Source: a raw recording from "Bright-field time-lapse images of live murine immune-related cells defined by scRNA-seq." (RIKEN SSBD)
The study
The depositors filmed single live mouse cells in bright field, then isolated each with an automated cell picker and assigned its type by single-cell RNA sequencing. One set covers three cell lines (T cell, leukemia, hematopoietic progenitor); the other covers primary peripheral blood mononuclear cells (CD4+ T, CD8+ T and B cells).

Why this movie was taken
It is one of many single-cell recordings linking the appearance of a live cell to its sequenced type, and was not chosen for any event. It shows one primary CD4+ T cell. No treatment, stimulus or control is recorded; medium, temperature and substrate are unknown. Imaging was greyscale transmitted light in one focal plane (Nikon Ti2-E, 20x); brightness is optical contrast and depends on focus, not a reporter. There are 30 frames, 1 min apart, 0 to 29 min. The field is a 32 x 32 µm crop, enlarged 4x (bicubic) to 400 x 400 pixels, 0.08 µm per pixel, with fixed contrast and no frames dropped or averaged. The crop appears to be re-centred on the cell in each frame (inferred), so travel cannot be read from position. Any other cell in view is of unknown type.

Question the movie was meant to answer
What do the shape, outline and bright-field texture of a live CD4+ T cell look like over about half an hour, and do they change?

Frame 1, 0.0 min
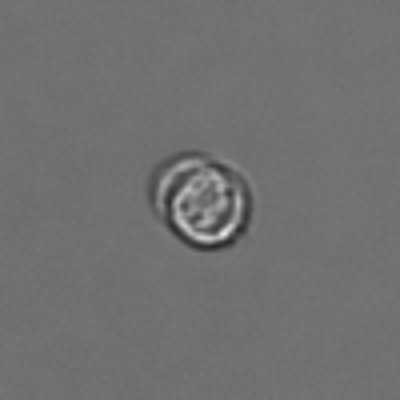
The system is one primary mouse CD4+ T cell, a helper lymphocyte that normally circulates in a small, quiescent form until its T cell receptor meets peptide on MHC class II. In resting T cells generally, the nucleus fills most of the volume, leaving a thin shell of cytoplasm with a few mitochondria and other organelles. Beneath the membrane, an actomyosin cortex holds the cell round. Local actin polymerisation pushes out lamellipodia, whereas pressure can lift a bleb where the membrane detaches from a weakened cortex. With no recorded stimulus, the movie asks how much this outline and interior change on their own over half an hour.

At the start the cell is compact but polarised. Its main body is roughly 7 µm across, consistent with a small, unblasted lymphocyte, and keeps a sharp, rounded rim. The mottled interior probably combines condensed chromatin with overlying organelles, which unlabelled bright field cannot separate. On one flank a smooth crescent with its own curved edge extends about 1.5 µm beyond the body and lacks visible granules. That suggests organelle-poor cytoplasm in a broad bleb or lamella, though a second cell or remnant partly hidden beneath could look similar. One frame cannot show whether it is growing, retracting or stable, or whether the cell is healthy.

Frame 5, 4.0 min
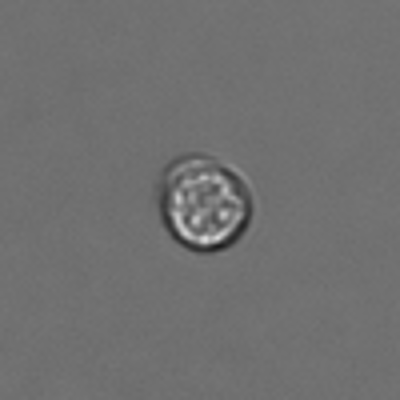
The T cell keeps reshaping its edge at one site while the rest of its cortex holds round. Over the first two minutes the cell shortens along this axis from about 9.4 to 8.9 µm, but the larger change is that the granular interior spreads outward until it lies close to the crescent's rim. By 3 min the crescent stands out broadly again, making the cell about 9.8 µm long, and by 4 min only a low cap remains. It therefore fluctuates within a minute or two rather than retracting steadily. This favours a live protrusion over an inert remnant, with actin assembly or cortical pressure probably pushing it out and actomyosin pulling it back. Blebs in other cells swell in about 10–30 s and retract over 1–2 min [PMC4632591], so one-minute sampling catches only parts of a cycle and cannot separate bleb from lamella.

The mottled interior also rearranges each minute, while the main body stays about 7 µm across. Organelles may be shifting, but the whole cell could instead be rocking, which would alter both the texture and the crescent's projected width. Slight focus drift could add to the texture change. The persistent flank hints at stable polarity, though migration cannot be judged here.

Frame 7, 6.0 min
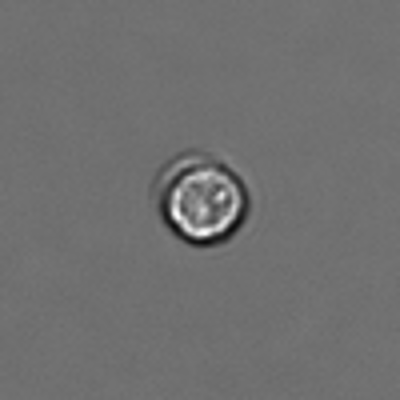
The T cell pushes its crescent out once more and then begins to lose it, leaving a rounded body and a thin skirt of cytoplasm on the same flank. At 5 min the crescent lengthens the cell from about 8.7 to 9.2 µm, and the body is slightly oval, with a brief shoulder beside the crescent. By 6 min the cell is back to about 8.5 µm and the body is rounder, still about 7 µm across. The rim between body and crescent, already visible at 0, 1 and 3 min, is now stronger. The crescent still reaches a little over 1 µm beyond it, but as a faint, smooth sheet wrapping about a quarter to a third of the circumference. A broad, low-contrast sheet fits a thin, actin-driven lamella better than a pressure-inflated bleb, so I now lean toward a lamella. Cortical myosin tension is probably rounding the thicker body, where the nucleus sits.

The interior looks smoother, but its pattern at 6 min largely matches that at 5 min, so little organelle movement is needed. The rim darkened at the same time, so a rise of the body or a focus shift could explain the smoother look and sharpen the apparent boundary. Repeated protrusion here strengthens the case for stable polarity.

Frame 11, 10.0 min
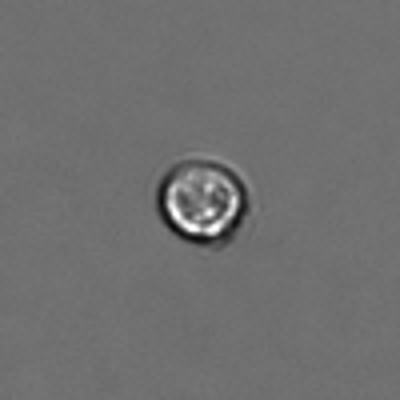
The T cell's thin skirt fades from view, and the whole body then reshapes instead of one edge. The crescent fades almost in place: from 7 to 9 min a trace still lies about 1.3 µm beyond the body's rim, at half or less of its 6 min contrast, and by 10 min it cannot be told from the halo. Its cytoplasm may have been withdrawn into the body or thinned out, but the rim keeps darkening, so the sheet may also have slipped out of focus. At 8 min a smooth cap lies inside the outline about a fifth of a turn from the crescent, and the flank on the crescent's other side forms a blunt corner. At 9 min the body is slightly oval, narrowing on the cap's side, with granules where the cap had been smooth. By 10 min it is rounder again.

The cap's filling fits cytoplasm and organelles moving into a protruded region, probably driven by cortical actomyosin, before tension rounds the cell. A rolling cell could present the same views.

A small nub appears roughly opposite the former crescent at 9 min, and by 10 min a faint tab extends about 0.5 µm near there. It could be a small rear tail, a retraction remnant or a new protrusion. Activity is no longer confined to one site, and the case for a fixed front is weaker.

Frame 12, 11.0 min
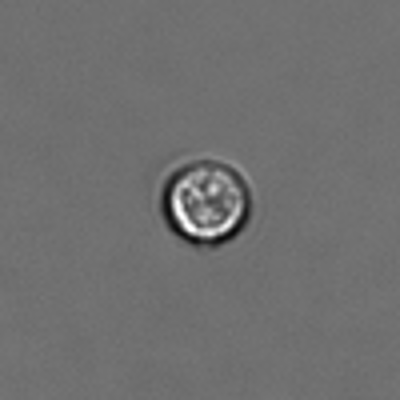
The T cell returns to its most nearly circular outline so far, as if cortical tension has evened out around the body. The slightly flattened flank beside the tab has filled out, and the body remains about 7 µm across, so this is a change of shape without obvious swelling. The tab has mostly withdrawn: only two tiny, faint points remain, centred about 20° around the edge from its former position. They could be the bases of a retracting fold, small ruffles or microvillus-like projections, or a new weak protrusion; they are close to the resolution limit.

A bright granule keeps nearly the same place relative to the body centre while others fade or appear. If it is the same structure, simple in-plane rotation does not explain the tab's shift, although tilting or focus change could still alter the texture. The tab's rapid loss makes a stable rear tail less likely and favours transient edge activity, probably actin-based.

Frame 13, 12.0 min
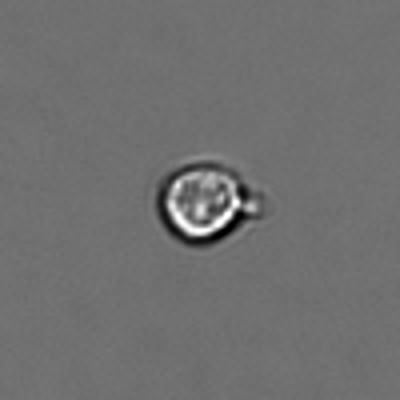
The T cell breaks its near-circular symmetry within a minute, pushing out a compact, rounded knob through a narrow neck. The knob is about 2 µm across, reaches roughly 1.5 µm beyond the body, and lies about a quarter turn from the two faint points, which are gone. The body tapers toward the neck and its flanks flatten there, so the knob is probably continuous with the cell and under tension, although an attached vesicle or fragment cannot be excluded.

Its bright centre and strong edges suggest a thicker lobe than the earlier skirt. Cytoplasm squeezed through a locally weak cortex, as in a bleb, would explain the shape and speed; a small uropod-like tail is also possible, since migrating T cells often have one. Without travel data, front and rear remain unknown.

The granule noted at 11 min cannot be followed, so the cell may have rolled, bringing a hidden protrusion into view. The round shape at 11 min was therefore a brief pause rather than a settled state.

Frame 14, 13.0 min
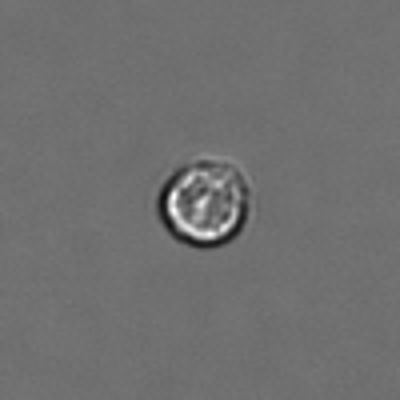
The T cell takes back its necked knob within a minute and rounds up again. No lobe or free fragment remains beside it, and the flanks that had flattened toward the neck have filled out into a body still about 7 µm across. This speed fits a bleb being drawn in as actin and myosin rebuild the cortex beneath its membrane, a step that takes 1–2 min in other cells [PMC4632591], and it weakens the idea of a lasting uropod. If the cell has rolled, however, the knob may be hidden above or below the body, or a loosely attached vesicle may have drifted out of view.

The cortex is not even all round. Next to the knob's former site, roughly an eighth of a turn away, the edge bulges slightly and its rim is blurred and broken. The rim on this side has been the fainter one from the start, so only the bulge and the breaks are new. Thin cytoplasm may be spreading there, either as a new low lamella or as the knob's contents being redistributed. The bright central patch already present at 12 min is now more elongated, which may be organelles shifting or a slightly different view of the nucleus.

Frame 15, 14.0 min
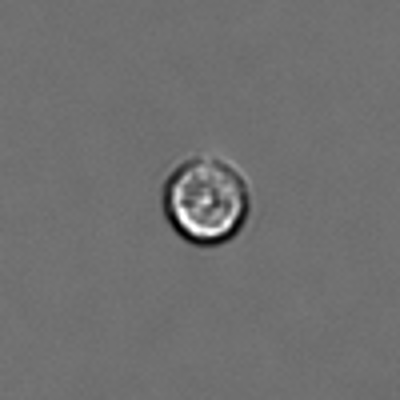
The T cell draws the low bulge back into its outline and tightens into a smooth, very slightly oval body. The bulging flank now follows the general curve with a clearer rim, and the shallow dent on the opposite side has filled out. The body is about 0.4 µm narrower along the bulge's axis but about as wide at right angles to it, so cortical actomyosin is probably redistributing cytoplasm rather than the cell shrinking. Withdrawal within a minute makes the bulge another transient protrusion, not an established front.

The cortex still looks uneven. About an eighth of a turn from the bulge, the rim is broken by a pale gap roughly 0.5 µm wide. This could be the base of a small fold or new protrusion, or a granule against the membrane; it need not be a hole. The rim is stronger on the far side, but it has been so in nearly every frame, which points to uneven lighting or a lasting asymmetry of the cell rather than a new tilt. A small change of view could still explain why a compact bright spot replaces the elongated central patch, without organelles having moved.

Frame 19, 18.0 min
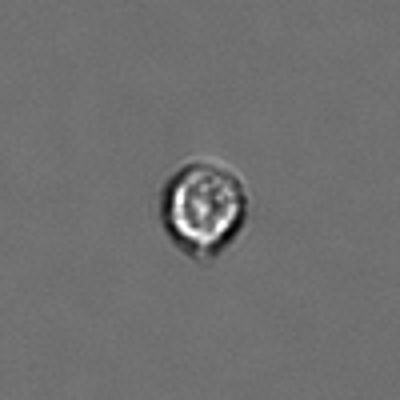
The T cell holds a round shape for about two minutes, then breaks symmetry again and ends as a teardrop. The pale gap in its rim has closed by 15 min, so it was transient, and the body stays nearly circular through 16 min. At 17 min the body becomes slightly oval: the rim blurs and bulges where the gap had been, the rim opposite turns unusually thick and dark, and a faint tuft appears on one flank. This one-sided change could be a low protrusion, a brief tilt of the cell, or both. By 18 min the blurred pole has a thin, faint but continuous rim again, the tuft is no longer distinct, and the opposite pole has drawn out into a broad-based point about 1 µm long.

The broad taper, without the earlier knob's narrow neck, suggests cortical actomyosin pulling the body toward a small attachment or tail, or a new protrusion drawing cytoplasm outward. A pale break at its tip resembles the 14 min gap, which may have been a similar projection seen more end-on. Rolling could also reveal an existing point. Activity therefore shifts among sites between quiet spells, with no lasting front established.

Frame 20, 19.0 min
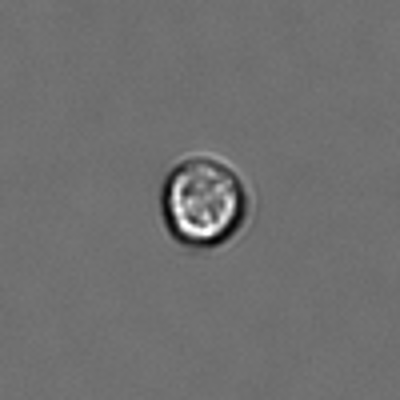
The T cell withdraws its pointed end within a minute and closes its outline, ending as a smooth, slightly oval body about 7 µm across. Where the teardrop tapered, the rim is now broad, dark and unbroken, so the pale break there was transient, like the one at 14 min. The small irregularity on one flank has also smoothed out. Cortical actomyosin has probably pulled the tip's cytoplasm back into the body. If the tip had been stuck to the substrate, that contact must have been weak. As with the tab and the knob, loss within a minute argues against a lasting uropod, although tilting could hide a short projection.

The bright central patch has broken up into scattered spots, but a granule cluster near the flank opposite the former tip keeps roughly its place. If it is the same cluster, a large roll is less likely and real retraction more so. The rim on that side remains weaker, as it has throughout, so uneven lighting or a lasting asymmetry of the cell explains it better than newly thinned cytoplasm.

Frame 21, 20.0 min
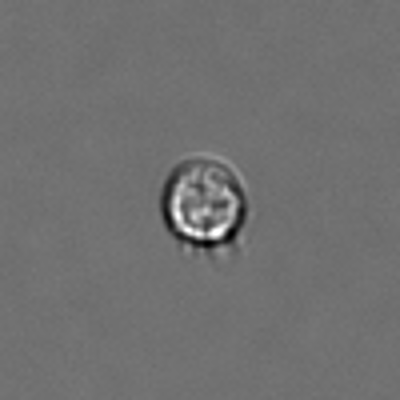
The T cell reactivates the pole where its teardrop tip had been, putting out a fringe of fine projections instead of one point. Four or so faint streaks reach up to about 1 µm beyond the rim, across roughly a quarter of the circumference, where the edge was smooth at 19 min. Beneath them the rim is slightly flattened and scalloped, so they probably arise from the cell surface. They run nearly parallel instead of fanning out from the cell's centre. Small actin-based ruffles or microspikes are possible, but parallel streaks suit at least as well retraction fibres or membrane tethers drawn out in one direction as the body pulls away from adhesions; the re-centred crop hides such movement. Out-of-focus folds may exaggerate their length.

Renewed activity at this pole after two minutes hints at a short-lived axis, though not an established front or rear. The opposite pole keeps the weaker, smooth rim it has had throughout, and the body stays about 7 µm across. The granule cluster there has given way to a curled pattern, weakening its use as evidence against rolling.

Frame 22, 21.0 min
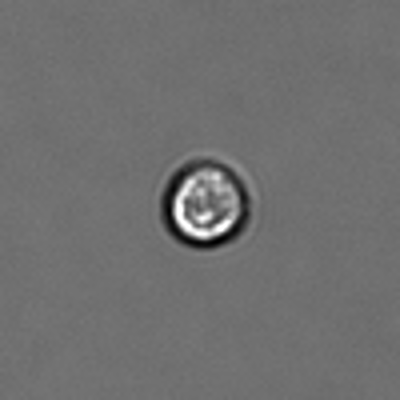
The T cell loses its fringe within a minute and rounds up into its most circular outline yet, about 7.4 µm across in every direction. The streaked pole is smooth again, and its scalloped rim has become a continuous curve. Such fast loss fits small actin-based ruffles or microspikes folding back into the surface, or thin tethers letting go. It argues against firmly anchored retraction fibres, which often outlast the movement that leaves them.

At the opposite pole, the weak rim has become darker, though it is still the faintest part of the circumference. The cell has shortened slightly toward the former fringe and widened across it, as cortical actomyosin would do by evening its tension. However, the rim darkened all round, so the cell may have risen or focus shifted, which could also strengthen the weak side and hide fine projections.

The curled pattern has given way to a bright patch nearer the formerly fringed pole; whether organelles moved or the view changed is unclear. A tiny nick in one flank's rim resembles the earlier pale gaps, and those were transient.

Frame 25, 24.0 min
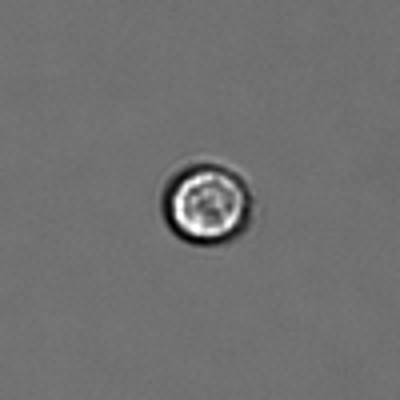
The T cell stays largely rounded for these three minutes, with only low, broad deformations and no knob, sheet or fringe. By 22 min the nick in its rim has closed, and the opposite flank forms a blunt corner with a thick, dark edge. The corner is still there at 23 min but gone at 24 min. Its thick, continuous rim suggests the cortex shifting body cytoplasm to that side, rather than a thin lamella spreading.

By 24 min the body is oval, about 7.6 µm along the corner-to-nick axis and 6.8 µm across it. Uneven actomyosin tension could squeeze it this way without volume loss, but tilting could too. A tiny bump now marks the rim near the former nick, perhaps a new ruffle, though it is close to the resolution limit.

The interior pattern changes at first but is largely kept from 23 to 24 min, when it is a mottled centre inside a more even bright ring. That match argues against a large roll in this last minute and suggests that organelles and nucleus can sit still while the outline changes. Part of the bright ring is probably light refracted by the rounded cell, so it need not mean organelles moved outward.

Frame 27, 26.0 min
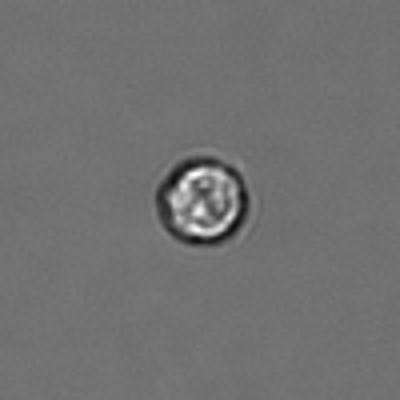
The T cell first lengthens smoothly, then pushes out a low bulge on one flank. At 25 min the tiny bump has gone, favouring a brief ruffle, and the body is an even oval, about 7.8 by 6.9 µm. By 26 min it is nearly as wide as long, but the flank opposite the former bump forms a blunt shoulder. A greyer, smooth crescent less than 1 µm thick lies outside the granular interior there. This suggests a thin wedge of organelle-poor cytoplasm, in a low bleb or early lamella, as the cortex yields or actin assembles. A bright patch behind the shoulder may be organelles moving in, or a lens effect of the new curvature.

The blunt corner of 22–23 min was on this flank, so activity may be recurring there, though rolling prevents certainty. A shallow dent a little under a third of a turn from the shoulder could reflect local contraction. The slightly larger outline fits flattening or tilt as well as swelling.

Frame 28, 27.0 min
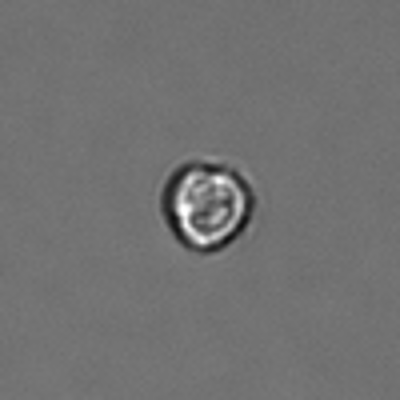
The T cell takes up its low bulge within a minute and bends its outline elsewhere, becoming blunt-cornered instead of rounding up. The shoulder has merged into a smooth curve, and its grey crescent has given way to a broad, dark rim. The thin cytoplasm has probably been drawn in or spread along that flank by cortical actomyosin, making another short-lived protrusion. A compact bright spot lies just inside the rim there, perhaps organelles that followed the cytoplasm, though refraction at the curved edge could produce it.

A dent remains on the same side of the cell and looks deeper, but its lowest point lies nearly a tenth of a turn closer to the former shoulder, with a pale break in the rim where the dent had been. Its persistence favours locally stronger contraction or a small surface fold over a passing flicker, one that shifts or widens along the cortex. A low corner has formed roughly opposite the former shoulder, and one end narrows between flattened flanks, as uneven cortical tension could cause. Overall size is nearly unchanged, arguing against obvious swelling. Slight tilting could still explain part of the new outline and the rearranged interior.

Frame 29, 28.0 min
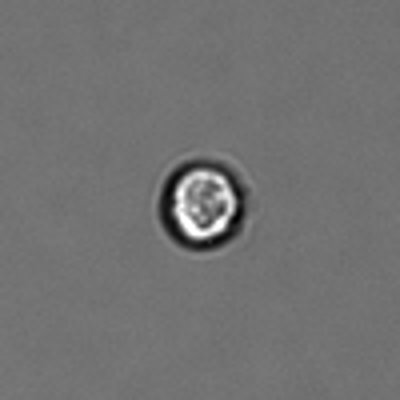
The T cell smooths most of its blunt corners but does not become smaller. The narrow end rounds off, while the outer outline stays about 7.6 by 7.4 µm and covers the same area. The dent and the pale break beside it have both gone, so the dent was a contraction or fold lasting only a couple of minutes, not a fixed feature. Cortical actomyosin is probably evening its tension around the body.

The dark rim has thickened from about 0.9 to 1.1 µm, and the bright interior inside it looks smaller. A cell pulled into a taller, rounder shape should narrow its outline, which this one has not done, so a rise or focus shift is the likelier cause, and organelles need not have moved inward. The bright spot inside the rim at 27 min has faded, as either refraction or rearrangement could explain.

Smoothing is not complete: a faint nub, under 0.5 µm, now projects close to where the low corner was, and a low, blunt corner lies about a sixth of a turn from it, with the flank between them slightly flattened. The nub may be a small actin ruffle or the old corner's last remnant, near the resolution limit.

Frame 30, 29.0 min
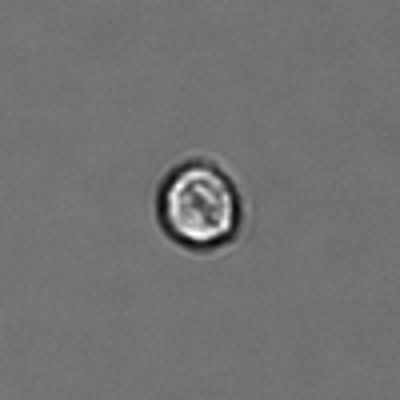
The T cell ends the recording still remodelling its cortex at small scale. The nub is gone within a minute, which favours a brief ruffle, though tilting could hide it. The low corner that lay about a sixth of a turn from it at 28 min is still there and now sharper, so it has lasted at least a minute. On the nub's other side the rim is greyer over a short stretch, with two faint, fuzzy bumps, where thin cytoplasm may be spreading. The body has become oval again, about 7.7 by 6.9 µm, so cortical actomyosin is probably pulling unevenly. The thinner rim and weaker inner ring come with a slightly smaller outline, which speaks against flattening and leaves a focus change or tilt. A bright bar beside a dark patch may be organelles, a nuclear fold or a new view.

Over half an hour the body stayed near 7 µm with no obvious swelling, blast-like growth or division. Protrusions rarely lasted beyond a few minutes and moved among sites, so this cell is dynamic without lasting polarity. Earlier hints of stable polarity were not borne out, but rolling limits tracking of sites, and activation state and migration remain untested.

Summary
A CD4+ T cell balances cortical actomyosin tension, which rounds it, against local actin assembly or pressure-driven blebbing, which pushes its edge out. These roles come from other work, since no molecule is labelled here. From 0 to 6 min a smooth, organelle-poor crescent fluctuated on one flank, probably a lamella, bringing the cell to 9–10 µm long at its widest reach. It then faded almost in place by 10 min, through withdrawal, thinning or loss of focus. The cell was nearly circular at 11 min, put out a necked knob at 12 min, probably a bleb, and had lost it by 13 min. After a round spell at 15–16 min it became a teardrop at 18 min, was smooth by 19 min, and put out a fringe of fine, nearly parallel projections at 20 min that was gone by 21 min, when the cell was at its most circular. From 22 to 29 min only low corners, bulges, a dent and tiny nubs appeared. The body stayed near 7 µm across, with no division or obvious growth. Shape changes therefore reversed within minutes, although rolling could mimic some of them.

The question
The movie answers this partly. Outline and shape clearly change: compare the crescent at 0 min, the near-circle at 11 and 21 min, the teardrop at 18 min, the oval at 24–25 min and the blunt corner at 29 min. The cell is small, with a dark rim, a bright inner ring and a mottled interior. The texture often becomes unrecognisable within a minute, but in some intervals (5–7 and 23–24 min, for example) much of the pattern is kept; one focal plane cannot separate organelle movement from rolling or focus drift. The rim's contrast rises by more than half from the first five minutes to 21–25 min, perhaps through rounding or focus. One side of the rim stays fainter until about 25 min, through uneven lighting or a lasting asymmetry of the cell. Re-centring hides migration, and one cell cannot show what is typical of CD4+ T cells; a B cell from the same set makes similar brief knobs.

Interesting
1. Fine projections (11 min), the teardrop tip (18 min) and the fringe (20 min) arise at about the same pole, and the fringe's streaks run parallel, as tethers to the substrate might. This could be a weak, intermittent adhesion site or axis that the shifting protrusions obscure. The fainter rim opposite is no support for it, because it is there in most frames. Confidence is low, because rolling or tilt could contribute. Labelling the centrosome and a uropod marker, with stage coordinates kept, would test it.

2. Broad protrusion early gives way to small, low deformations after 21 min. The cell could be settling after handling or losing adhesion, but the steady rise in rim contrast means that thin sheets may also have become harder to see. Another CD4+ T cell in the set still pushes out a blunt cap at 29 min, so settling is not general. Confidence is moderate for the pattern and low for the cause. Longer recordings of many cells, with several focal planes, interference reflection to show contact and a viability dye, would help.

3. The knob came and went between frames one minute apart. It could be a bleb, whose swelling (10–30 s) and retraction (1–2 min) in other cells [PMC4632591] roughly fit, or a vesicle that was then lost. Confidence in a bleb is moderate. Membrane and F-actin labels imaged every second or so, with and without blebbistatin, would separate these.

